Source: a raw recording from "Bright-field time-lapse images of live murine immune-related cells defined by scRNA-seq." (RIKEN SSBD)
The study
The depositors filmed single live mouse cells in bright field, then isolated each with an automated cell picker and assigned its type by single-cell RNA sequencing. One set covers three cell lines (T cell, leukemia, hematopoietic progenitor); the other covers primary CD4+ T, CD8+ T and B cells.

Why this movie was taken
It is one recording of many in a collection pairing live-cell images with a sequencing-defined type; it was not chosen for a particular event. The cell was typed as the T cell line; the three lines were apparently imaged as a mixture (inferred from the file name). Greyscale transmitted light, Nikon Ti2-E, 20x objective, one focal plane, no fluorescent marker; brightness is optical contrast and depends on focus. 30 frames, 1 min apart, 0 to 29 min. The field is a 32 x 32 µm crop, enlarged 4x to 0.08 µm per pixel, so fine detail is interpolated. The crop appears re-centred on the cell in each frame (inferred), so travel cannot be read, and nearby objects may shift because the crop moves. Any other cell in view is of unknown type. No treatment or control is recorded; medium, temperature and substrate are unknown.

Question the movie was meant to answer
No specific question is recorded; what do this cell's shape, outline and internal texture look like over 29 min, and do they change?

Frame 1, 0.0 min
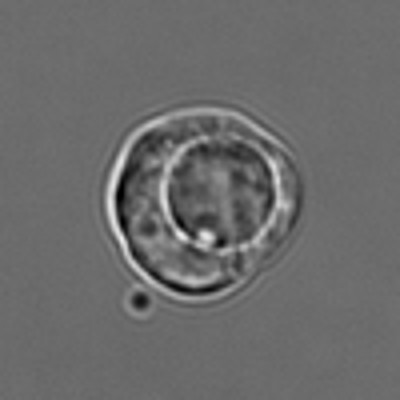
A single cell typed by sequencing as the T cell line is being followed, unstained, for 29 minutes. Lymphoid cells of this kind normally hold a large nucleus inside a thinner layer of cytoplasm with mitochondria and vesicles, and an actin cortex under the membrane sets their shape. When the cortex contracts or loosens locally, the cell rounds, blebs or extends a lobe. With no treatment recorded, the movie asks how much outline and interior change unprompted.

The cell is now rounded, about 15 µm across, and spreads no obvious lamellipodium or uropod. Its membrane is continuous, but one side bulges in a low, weakly contrasted lobe, perhaps a thin protrusion or shallow bleb. Inside lies an eccentric, almost perfectly circular compartment about 9 to 10 µm wide. Its size suits a nucleus, but so smooth and sharp a border would also suit a large vacuole or an engulfed body, and one focal plane cannot decide. A compact refractile granule sits at its margin, possibly a lipid droplet or dense vesicle. The surrounding cytoplasm is granular and widest opposite the lobe, presumably holding most of the organelles. The intact outline gives no sign of lysis, though viability cannot be judged from one frame.

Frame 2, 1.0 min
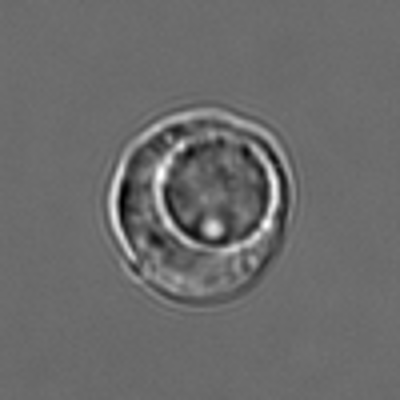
The cell is remodelling its cortex within a minute. The low lobe beside the compartment has retracted, bringing the membrane there close against the compartment's border. Meanwhile the neighbouring edge, bordering the wide cytoplasm, has pushed out slightly into a broad, weakly contrasted bulge. The compartment and its granule keep nearly the same bearing, so simple in-plane rotation of the whole cell is unlikely. Probably the actin cortex re-formed and contracted under the old lobe while a softer neighbouring stretch yielded to internal pressure. In T cells made to bleb by reducing Arp3, the membrane advances before actin refills the bulge (PMC7028084); actin is not labelled here, and two frames cannot separate a travelling bulge from a new one.

The compartment stays round and about 9 to 10 µm across, so the cortical change has not visibly deformed it. Its granule now appears just inside the border rather than on it, so a nucleolus becomes possible alongside a droplet or vesicle, though a slight focus change could also cause this.

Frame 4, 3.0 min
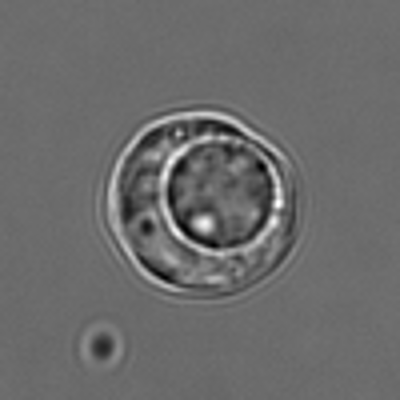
The body inside the round compartment proves mobile. It first slides about 2 µm along the inner border in a minute, roughly 40° around, then drifts partly back, staying nearly 3 µm from the centre. The compartment remains circular and steady in size. A nucleolus sits embedded in chromatin, so this would require the whole nucleus to swing quickly and reverse, which weakens my nucleolus suggestion. Yet the mottling around the body also changes, neither staying put nor clearly swinging with it, so the body was not simply drifting through a still interior. A granule in a fluid vacuole, an engulfed body turning, or out-of-plane rolling of the cell all remain possible.

The cortex keeps remodelling: the bulge over the wide cytoplasm has drawn in, while the membrane beside the compartment now dips slightly and swells again into a low, faint lobe next to the dip. Bulging thus returns near the first site, as expected if contraction and yielding alternate around the edge.

Small dark bodies lie outside the cell, as one did at the start; nothing shows the cell released them.

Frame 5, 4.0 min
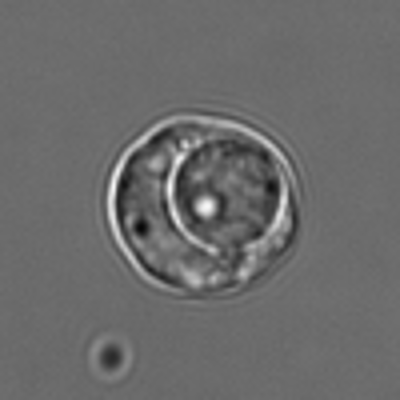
The compartment's border has stopped reading as a closed ring. On the side facing the thinner cytoplasm, granular material interrupts it over roughly 2 µm, and the opposite arc has lost its sharp edge, while the compartment remains about 9 µm across. A nuclear indentation could look like this; lymphoid nuclei are often notched where the centrosome and Golgi sit. A membrane opening is possible too, but tilt or a focus change could dim the border, so I would not call it rupture.

The refractile body has moved about 1.3 µm relative to the compartment, mostly around it, and now lies about 2 µm from the centre, some 0.5 µm further in. A dark cytoplasmic granule barely shifts, so in-plane rotation of the whole cell cannot explain this. The mottled interior suits chromatin or an engulfed body better than a clear fluid vacuole.

Outside, the dip has smoothed and the lower cortex beside the compartment now bulges at a blunt corner, consistent with continuing shifts in cortical tension.

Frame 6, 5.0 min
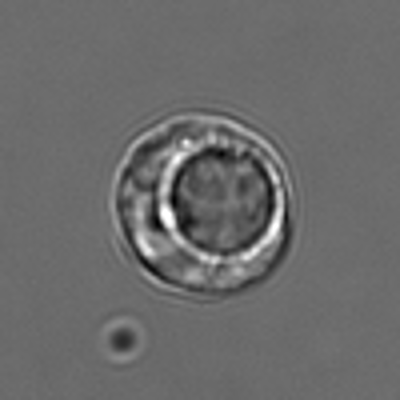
The round compartment is enclosed again: its border now runs nearly continuously across last minute's gap, and it stays about 9 µm across. A real membrane opening would probably have let it leak or deform, so I now think the gap was a shallow infolding or a part of the border lying out of focus. Small granules now crowd its upper border, where the edge is irregular.

The refractile body is gone from the interior, and a bright thickening sits on the border about 3 µm away. It may have drifted back to the wall, or left the focal plane while the thickening is something else. The isolated dark cytoplasmic granule has also disappeared, and a streak has appeared in the wide cytoplasm. So many simultaneous changes, with a fainter outer edge, suggest the cell rolled or the focus moved, so this step does not show independent granule transport.

The cortex beside the compartment has smoothed its blunt corner, and the cell remains intact and rounded.

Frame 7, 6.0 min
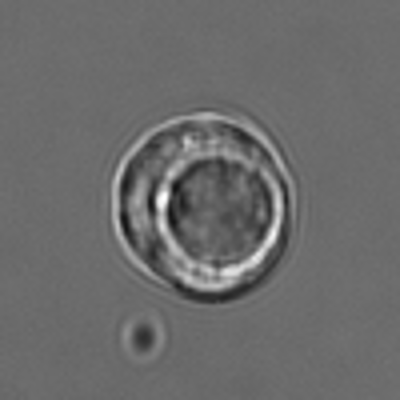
The cell seems to be turning as a unit. The bright thickening on the compartment's border, the bright arc opposite and the streak in the wide cytoplasm have all shifted the same way, by roughly 20 to 30°. The compartment's off-centre position swings with them, so it now sits about 0.8 µm closer to the lower cortex, where the cytoplasm thins, and leaves a wider layer above. This favours last minute's rolling explanation over focus drift alone. A loosely attached cell could be turned by its shifting cortex or simply by the medium. The granules crowded above the compartment barely follow, so some tilt or independent motion is probably added.

The compartment stays near its earlier size and round, but its mottling has softened, which tilt or focus could also cause. Below it, the cortex bulges by about 0.5 µm beside a slight dip, so surface remodelling continues without an obvious protrusion.

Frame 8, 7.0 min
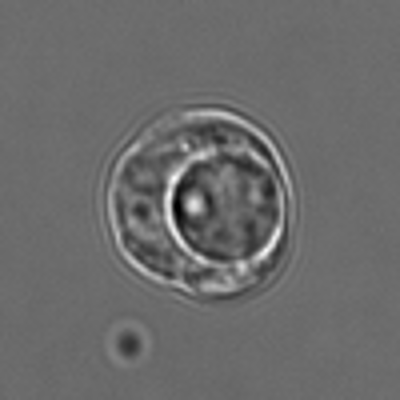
The cell has probably tilted back in depth, or returned toward its earlier focal plane, rather than reorganised its interior. The refractile body is again visible inside the compartment, about 2.5 µm from its centre, just as an isolated dark granule reappears in the wide cytoplasm, the streak there fades and the mottling sharpens. The turn in plane has not been undone, because the body now sits about 35° further around than when last seen inside. My 5-minute suggestion that the body drifted to the wall now looks less likely than its having left focus, although it lies at nearly the same bearing as the vanished border thickening. Its return near its former depth suits something held in a turning compartment, so I would restore a nucleolus in mottled chromatin as a serious possibility. An engulfed body still fits too.

The compartment remains round, about 9.3 µm across, but now sits almost against one side of the cortex. Elsewhere, the upper membrane over the wide cytoplasm has flattened into a faint shoulder and the lower edge keeps a small notch, so cortical tension probably remains uneven.

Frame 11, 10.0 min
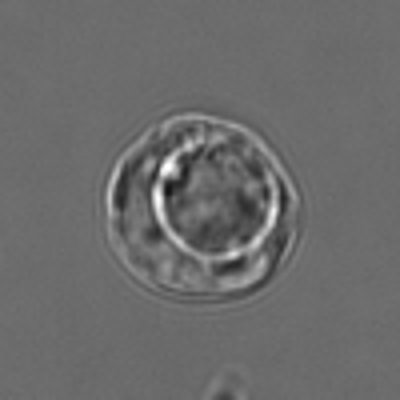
The compartment and its contents are turning again, this time stepwise enough to follow. The refractile body stays close to its place for a minute, then swings upward through roughly 35° while moving outward, from about 2.7 to 4.5 µm from the compartment's centre, and now merges with the border. That revises my 7-minute note: the border thickening at 5 minutes may well have been this same body. A body held just under the surface of a roughly spherical nucleus would appear to move outward like this as the nucleus rolled, and in other cells nucleoli often contact the envelope. Independent drift within a vacuole still fits. The dark cytoplasmic granule, if it is the same one, shifts the opposite way, so simple in-plane rotation of the whole cell is unlikely.

The compartment has also moved off the nearby cortex, opening a strip of cytoplasm more than 1 µm wide. Its upper border breaks up, closes and turns granular again without collapse, which favours overlapping organelles or a fold over rupture. The cortex beside the new strip now pushes out a blunt corner, probably from shifting tension.

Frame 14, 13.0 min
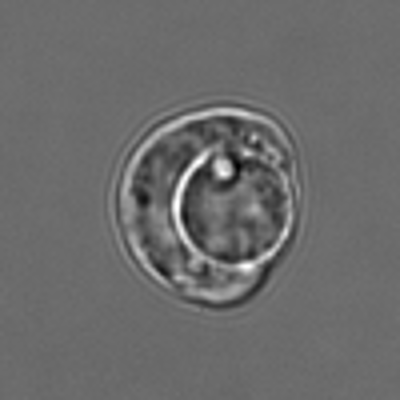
The cell is probably turning again, carrying contents and compartment together. The refractile body swings about 40° around the compartment, in two steps with a pause between, and ends clear of the border, about 3 µm from the centre. The granules crowding the upper border shift the same way, by very roughly 40 to 50°. A dark granule in the wide cytoplasm, if it is the same one, also goes round about 35° in this sense, mostly in the first minute. This weakens my 10-minute doubt about whole-cell rotation, though the body's inward move still requires tilt or independent motion. The border stays open or indistinct beside the body throughout, so the body may sit in a fold of the nucleus, beside cytoplasmic organelles, and not within chromatin. A droplet above or below the nucleus could look the same.

The compartment presses back against the nearby cortex within the first minute and stays round. Meanwhile, a granule-filled peak rises over its upper side, then relaxes into a smooth arc. Later, a lobe swells below, creased where it meets the compartment, as expected if cortical tension shifts and cytoplasm is displaced.

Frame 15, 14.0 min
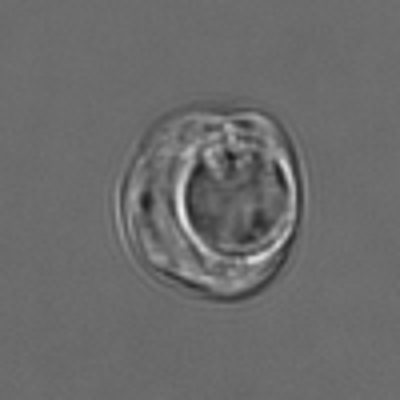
The cortex changes its pattern of tension within this minute, while the wide cytoplasm largely stays put. The membrane above the compartment draws in to a shallow dip, the edge over the wide cytoplasm flattens on its lower side, and the crease beside the lower lobe smooths as that lobe blends into the outline. Probably the cortex contracts locally and displaced cytoplasm fills the old crease.

The dark cytoplasmic granule moves less than about 0.5 µm, so the cell has not turned appreciably in plane. Yet the refractile body has lost its compact shape, and irregular granular material now lies there, extending from the dip into the compartment across a border interrupted for roughly 7 µm. Cytoplasm pressing into a nuclear fold would fit, as would organelles overlying the nucleus. The body need not have broken up: the fainter upper edge and a second contour inside the lower border suggest tilt or defocus. The compartment remains about 9 µm across, so nothing indicates rupture.

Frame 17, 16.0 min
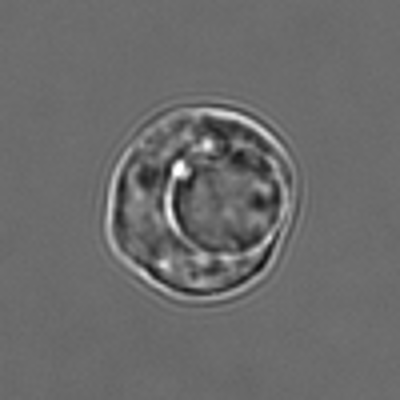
The cell is probably rolling out of the focal plane while its cortex relaxes and tightens again. The dark cytoplasmic granule moves toward the upper cortex by about 2 µm, mostly in the first minute, and a dark patch on the other side of the compartment moves the same way by roughly 1.4 µm. Turning in plane would carry them in opposite directions.

The compartment's border first becomes nearly continuous, without collapse, then is interrupted again above, where a second refractile granule sits. Organelles overlying the nucleus, or a shallow fold, therefore fit last minute's 7 µm gap better than any lasting opening. A compact refractile body now lies on the border, about 4.5 µm from the centre. If it is the earlier one, it did not break up, but another granule could have come into view.

The upper dip fills and the outline rounds up, then flattens along both lower sides, leaving a blunt corner, as uneven cortical tension would produce. The membrane's reversed contrast indicates a change in focus or height, so the depth of the roll is uncertain.

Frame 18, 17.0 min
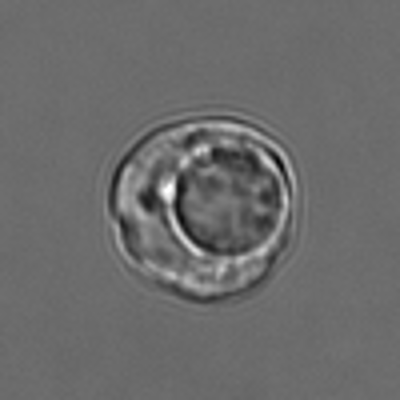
The cell's contents probably swing back partway, mostly around the compartment. The refractile body slides about 2 µm along the border, roughly 20°, while the dark cytoplasmic granule beside it moves nearly 2 µm the same way, largely undoing its last shift. The granules above follow by only about 10°, so the cell is not turning rigidly in plane; tilt or local cytoplasmic flow must contribute.

The compartment stays round and about 9 µm across. Its dark inner margin now runs past the refractile body, placing it apparently just outside. If it is the same body, a vesicle or droplet against a nucleus fits better than the nucleolus I restored at 7 minutes, although overlap in depth could mislead. The upper border is a beaded but nearly closed line, again arguing against rupture.

The upper cortex has drawn in by almost 1 µm, a small crease has formed beside the wide cytoplasm, and a blunt bulge points down, as uneven cortical contraction would produce. Membrane contrast has partly reversed again, so some of this may be height or focus.

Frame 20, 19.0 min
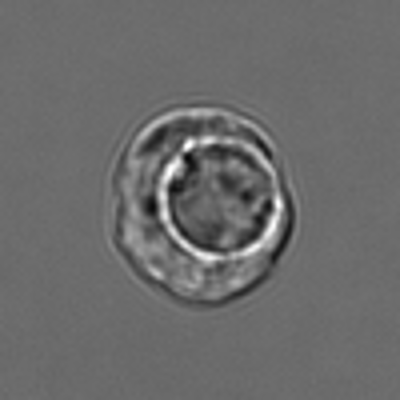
The cell lets its upper cortex bulge while the compartment holds together, and most of it does not turn in plane. The dark cytoplasmic granule stays within about 0.5 µm. In the first minute, the outline becomes angular and granular material again interrupts the compartment's upper border. A minute later, the border forms the most complete ring so far, about 9.5 µm across, so overlying organelles, a shallow fold or a change in depth explain the gap better than rupture.

Above that ring, the cytoplasm now fills a smooth, weakly contrasted dome, while the edge over the wide cytoplasm dips slightly. The cell lengthens from roughly 14.7 to 16 µm along that axis, probably as uneven cortical tension displaces cytoplasm upward, though reversed membrane contrast suggests some change in height.

The refractile body loses its compact shape and merges into a thickened, scalloped stretch of border; smearing, tilt or defocus could each do this. The brightest part of that stretch lies about 20° back around from the body's starting place, and border beads shift likewise, so the compartment's surface may have turned slightly. Dark clumps inside the compartment suit heterochromatin, favouring a nucleus over a clear fluid vacuole, but an engulfed cell remains possible.

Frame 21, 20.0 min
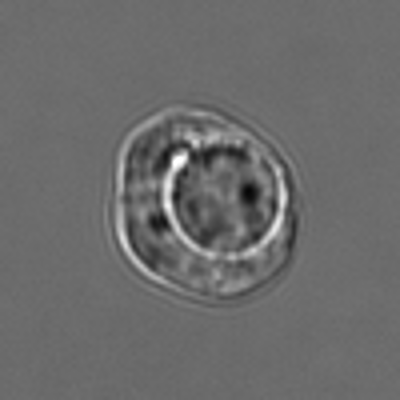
The cell seems to redistribute its cortical tension again. The upper dome collapses on the side away from the wide cytoplasm, where the edge is now nearly straight, while the dip over the wide cytoplasm fills into a smooth bulge. The lower edge draws in, so the cell shortens from about 16 to 15 µm. Local contraction pushing cytoplasm aside would fit, though the membrane's altered contrast means height or focus may contribute.

As the dome flattens, granular cytoplasm again roughens and interrupts the compartment's upper border. Cortical shape does not predict this reliably: the same border was granular under a raised peak at 11 minutes, yet nearly closed under a retracted cortex at 17. Overlying organelles, a shallow fold or a change in depth could each explain it; the compartment keeps its size, arguing against rupture.

A compact refractile body again sits at the gap's edge, so smearing or defocus explains its earlier loss better than breakup. The dark cytoplasmic granule shifts about 1.4 µm, while a dark spot inside the compartment strengthens almost in place, so the cell is not simply turning in plane. That spot could be chromatin or a nucleolus coming into focus.

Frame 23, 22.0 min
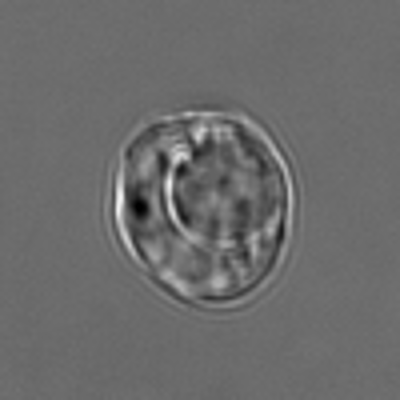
The compartment loses more of its sharp border than at any earlier point, yet the cell stays intact and its outline rounds up. The border first parts on the lower side, where a faint line runs off toward the cortex. A minute later it is sharp mainly beside the wide cytoplasm, with granular streaks below and mottled material blending toward the far cortex. The upper cortex that was straight has bulged outward while the upper gap widens, so cortical flattening is again not needed to open it. Upper and lower border fade together, as a change in height would produce.

Overlying organelles or a lobed nucleus tilting through focus fit best. Membrane contrast on that side has reversed, so height probably contributes. Rupture or envelope breakdown before mitosis is less likely, with one arc preserved and no condensed chromosomes evident.

The dark cytoplasmic granule moves about 2 µm from the compartment toward the cortex, mostly in the first minute, while creases beside the wide cytoplasm appear and largely smooth. Cortical flexing may displace cytoplasm there, although rolling could also shift the granule.

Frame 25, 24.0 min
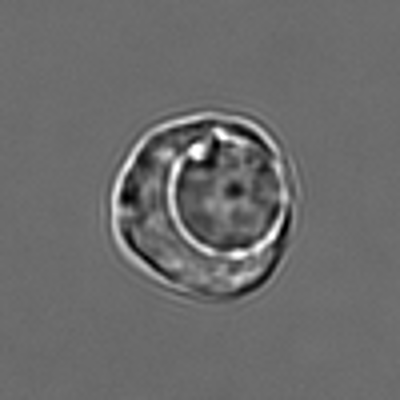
The compartment recovers its border, so it was neither ruptured nor entering mitotic envelope breakdown. In the first minute the lower arc extends, still running off toward the cortex like a tail, and the far side re-forms beside the membrane. A minute later both join in a nearly complete ring, about 9 to 10 µm across. This speed and unchanged size favour tilt or focus for the 22-minute loss, and make the broadly lobed nucleus I offered then less likely.

Only a notch about 2 µm wide remains above, with the compact refractile body at its edge. A vesicle or droplet lodged in a shallow nuclear fold would fit, although an engulfed body is not excluded. Inside, a distinct dark spot near the centre could be a nucleolus or chromatin clump in focus.

The dark cytoplasmic granule ends against the cortex, while the membrane below it stays flattened and the other side kinks where the compartment abuts it. Uneven cortical tension probably continues, without any protrusion.

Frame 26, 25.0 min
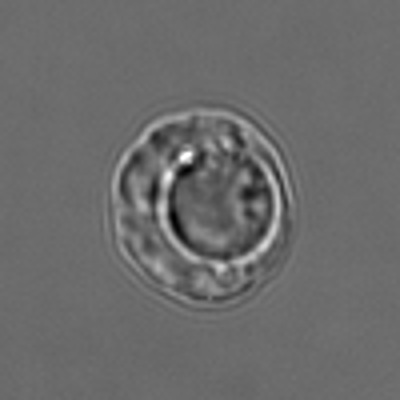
The round compartment slides about 1 µm away from the side cortex it was pressing against, toward the wide cytoplasm, and a thin cytoplasmic strip opens behind it. The compact refractile body travels with it, keeping nearly the same bearing and staying at the border. That suggests the body is lodged against or tethered to the compartment, rather than loose in the cytoplasm, at least over this minute.

The notch widens again to roughly 4 to 5 µm and granular cytoplasm fills it, so the near-complete ring at 24 minutes was brief. The compartment keeps its width and the remaining border is intact, which still argues against rupture. The central dark spot is gone, while two dark spots lie about 2.5 µm off-centre. Chromatin or a nucleolus could have rolled aside, or different clumps come into focus.

The cortex rounds up where it was flattened and kinked, leaving a slight dent above the wide cytoplasm, probably as tension evens out. The fainter, doubled membrane suggests some change in height.

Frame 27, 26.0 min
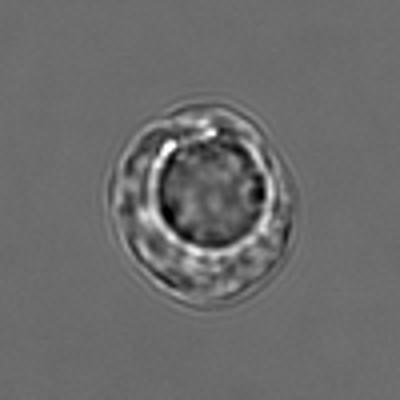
The round compartment keeps sliding toward the wide cytoplasm and now also toward the upper cortex, about 1.2 µm in the minute. It narrows the cytoplasm on those sides and leaves a granular layer nearly 4 µm deep below. The compact refractile body again moves with it at almost the same bearing, now drawn out along the border, which strengthens the case that it is held there.

A thin line bridges much of the granule-filled notch and ends at a second refractile granule. Beyond the granule the upper border is still indistinct, but the compartment keeps its width, so a fold or overlying organelles still fit better than an opening.

Inside, the two dark spots give way to one larger spot against the border, about 3.6 µm from the centre. A chromatin clump or nucleolus rolling outward would do this, but different material may have come into focus.

The upper cortex swells into a low dome, with the dent beside it sharpening into a crease. Cytoplasm displaced by the compartment could contribute, though the lower membrane's reversed contrast suggests a height change.

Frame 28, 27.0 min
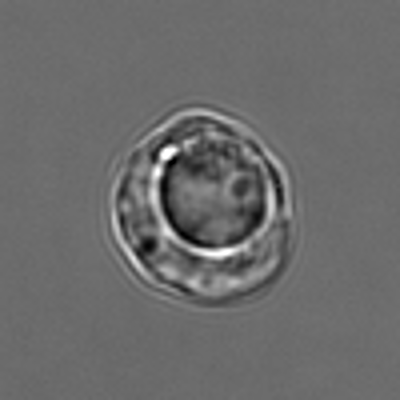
The round compartment has stopped sliding: it shifts only about 0.2 µm, and the compact refractile body stays at the same place on its border, so this minute adds little to the case for tethering. Inside, the dark spot now lies about 2.4 µm from the centre instead of 3.6 µm, clear of the border and ringed by a pale halo. If it is the same spot, a nucleolus or chromatin clump could have tilted inward, but a vesicle above or below the nucleus, or different material in focus, would look similar, and the halo may be optical.

The line bridging the notch is reduced to a short spur and the second refractile granule is gone, so that bridge was probably not lasting closure. Granular material again covers the upper border, while the rest stays sharp, still arguing against rupture.

The cortex pulls the low dome into a blunt peak with straighter flanks and smooths its crease, probably as tension shifts, although the membrane's reversed contrast suggests a height change. That may also explain the dark granule's reappearance in the wide cytoplasm.

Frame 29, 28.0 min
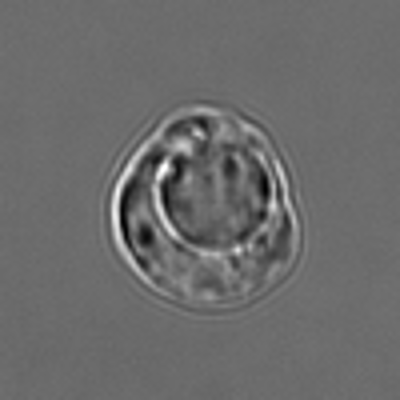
The round compartment or its surroundings turn, while the cytoplasm beside it largely stays behind. The compact refractile body slides about 1.4 µm along the border, roughly 15 to 20° away from the notch, and the dark spot inside shifts about 2 µm in the same rotational sense, if it is the same spot. The dark cytoplasmic granule instead moves less than 1 µm, the opposite way. Nuclei can rotate within the cytoplasm, but in Caco-2 cells they do so at about 80° per hour (PMC12387757), far slower than this. The spot also swings much further than the body, by about 50°. Tilt of a loosely held cell or different material in focus is therefore more likely than motor-driven rotation alone. The spot's halo is mostly lost, so it was probably at least partly optical.

The compartment shifts only about 0.5 µm toward the side cortex and stays about 9 µm wide, although its border beads on the lower side. Granules remain in the notch, and a second refractile one has come into view under the upper cortex.

The cortex rounds its peak, dips beside the compartment and bulges below that dip, probably from uneven tension, with some contribution from the membrane's altered focus.

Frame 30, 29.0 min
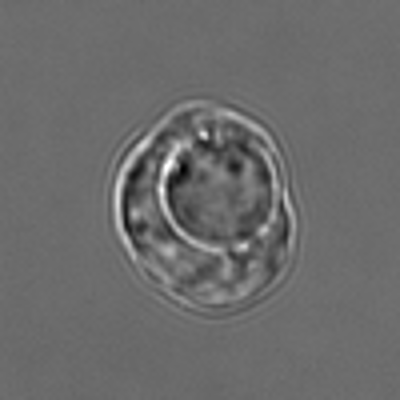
The round compartment stops turning and moves as a unit: its border, the compact refractile body and the inner dark spot all shift about 0.3 to 0.5 µm, mostly toward the nearby side cortex, with little change in bearing. The mottling inside keeps its pattern too. The 28-minute turn therefore did not continue, while the spot's steadiness supports a nucleolus or chromatin clump held in a nucleus, although an engulfed body remains possible. The cytoplasmic dark granule fades and moves about 0.9 µm differently, so local flow or a depth change acts there.

The upper notch stays open, with about 4 to 5 µm of weak border and a refractile granule still in it, again fitting overlying organelles or a fold.

The upper cortex domes beside a dip that persists from the last minute, and the cell narrows slightly, probably from uneven tension, though altered membrane contrast limits this. Over 29 minutes, the cell has stayed intact and rounded, repeatedly reshaping its cortex without sustained polarization or division.

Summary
An unstained, rounded T-line cell repeatedly reshapes its edge while keeping an off-centre, round compartment about 9.3 µm wide, possibly its nucleus. In T cells, a weakened actin cortex lowers cortical tension and lets the membrane bleb (PMC7028084), so uneven contraction could produce these shallow, reversible bulges; the movie does not show actin. A side lobe present at 0 min retracts by 1 min, the cell is nearly round at 6 min, its lower sides flatten by 16 min, its upper dome lengthens it to about 16 µm at 19 min, and a dome and side dip are present at 29 min.

The compartment stays round and constant in size while the granules around it rearrange. A refractile body, if it is the same one throughout, moves from the compartment's lower border at 0 min about 145° around to its top by 13 min, then goes back and forth beside the upper border over roughly 60°. The compartment's border loses sharpness at 22 min and recovers by 24 min, which argues against rupture or mitotic envelope breakdown. Rolling and focus changes probably account for many of the internal changes.

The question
The movie answers this partly. The cell's overall form is clear: it remains rounded, roughly 15 to 16 µm across, with a continuous outline, an off-centre round compartment and granular cytoplasm widest on one side. The outline does change: compare the lobe at 0 min, the rounder edge at 6 min, the flattened sides at 16 and 24 min, and the dome and dip at 29 min. No sustained polarization, division or lysis appears.

Changes in texture are less certain. Granules and dark spots move, appear and vanish, but one plane cannot separate transport from rolling or focus. The compartment's identity stays unproven. Three other cells of this line also stay rounded and reshape their edges, but in none does such a smooth, steady compartment persist. One re-centred cell cannot show migration, and four cannot define the line.

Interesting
1. The compartment may turn relative to the cytoplasm. The refractile body swings up to about 40° in a minute, while a dark cytoplasmic granule sometimes follows, sometimes stays and sometimes goes the other way. The compartment's mottling keeps its pattern in several minutes when the body is still, but does not clearly swing with the body when it moves, and nuclei in Caco-2 cells rotate only about 80° per hour (PMC12387757). Rolling or tilting is therefore more likely than motor-driven rotation. Confidence is low. Test: confocal z-stacks with DNA and mitochondrial dyes, with and without microtubule or dynein inhibitors.

2. Granular material interrupts the compartment's upper border repeatedly, clearly from 8 min, often with a refractile body beside it. This could be a shallow nuclear fold holding organelles, perhaps near the centrosome, or simply overlying material. Upper and lower borders tend to fade and sharpen together, which points to tilt or focus as part of the cause. Confidence is moderate that the site recurs, low on the cause. Test: label lamin, centrosome, Golgi and lipid droplets in three dimensions.

3. The smooth, sharply bordered compartment may be an engulfed cell or body rather than the nucleus, since the other T-line cells lack one. Dark internal clumps also suit chromatin, and a leukemia-line cell filmed the same way briefly shows a similar ring. Confidence is low. Test: DNA and membrane dyes, looking for a second, crescent-shaped nucleus as in entosis (PMC10907354), and checking the sequencing data for a mixed profile.

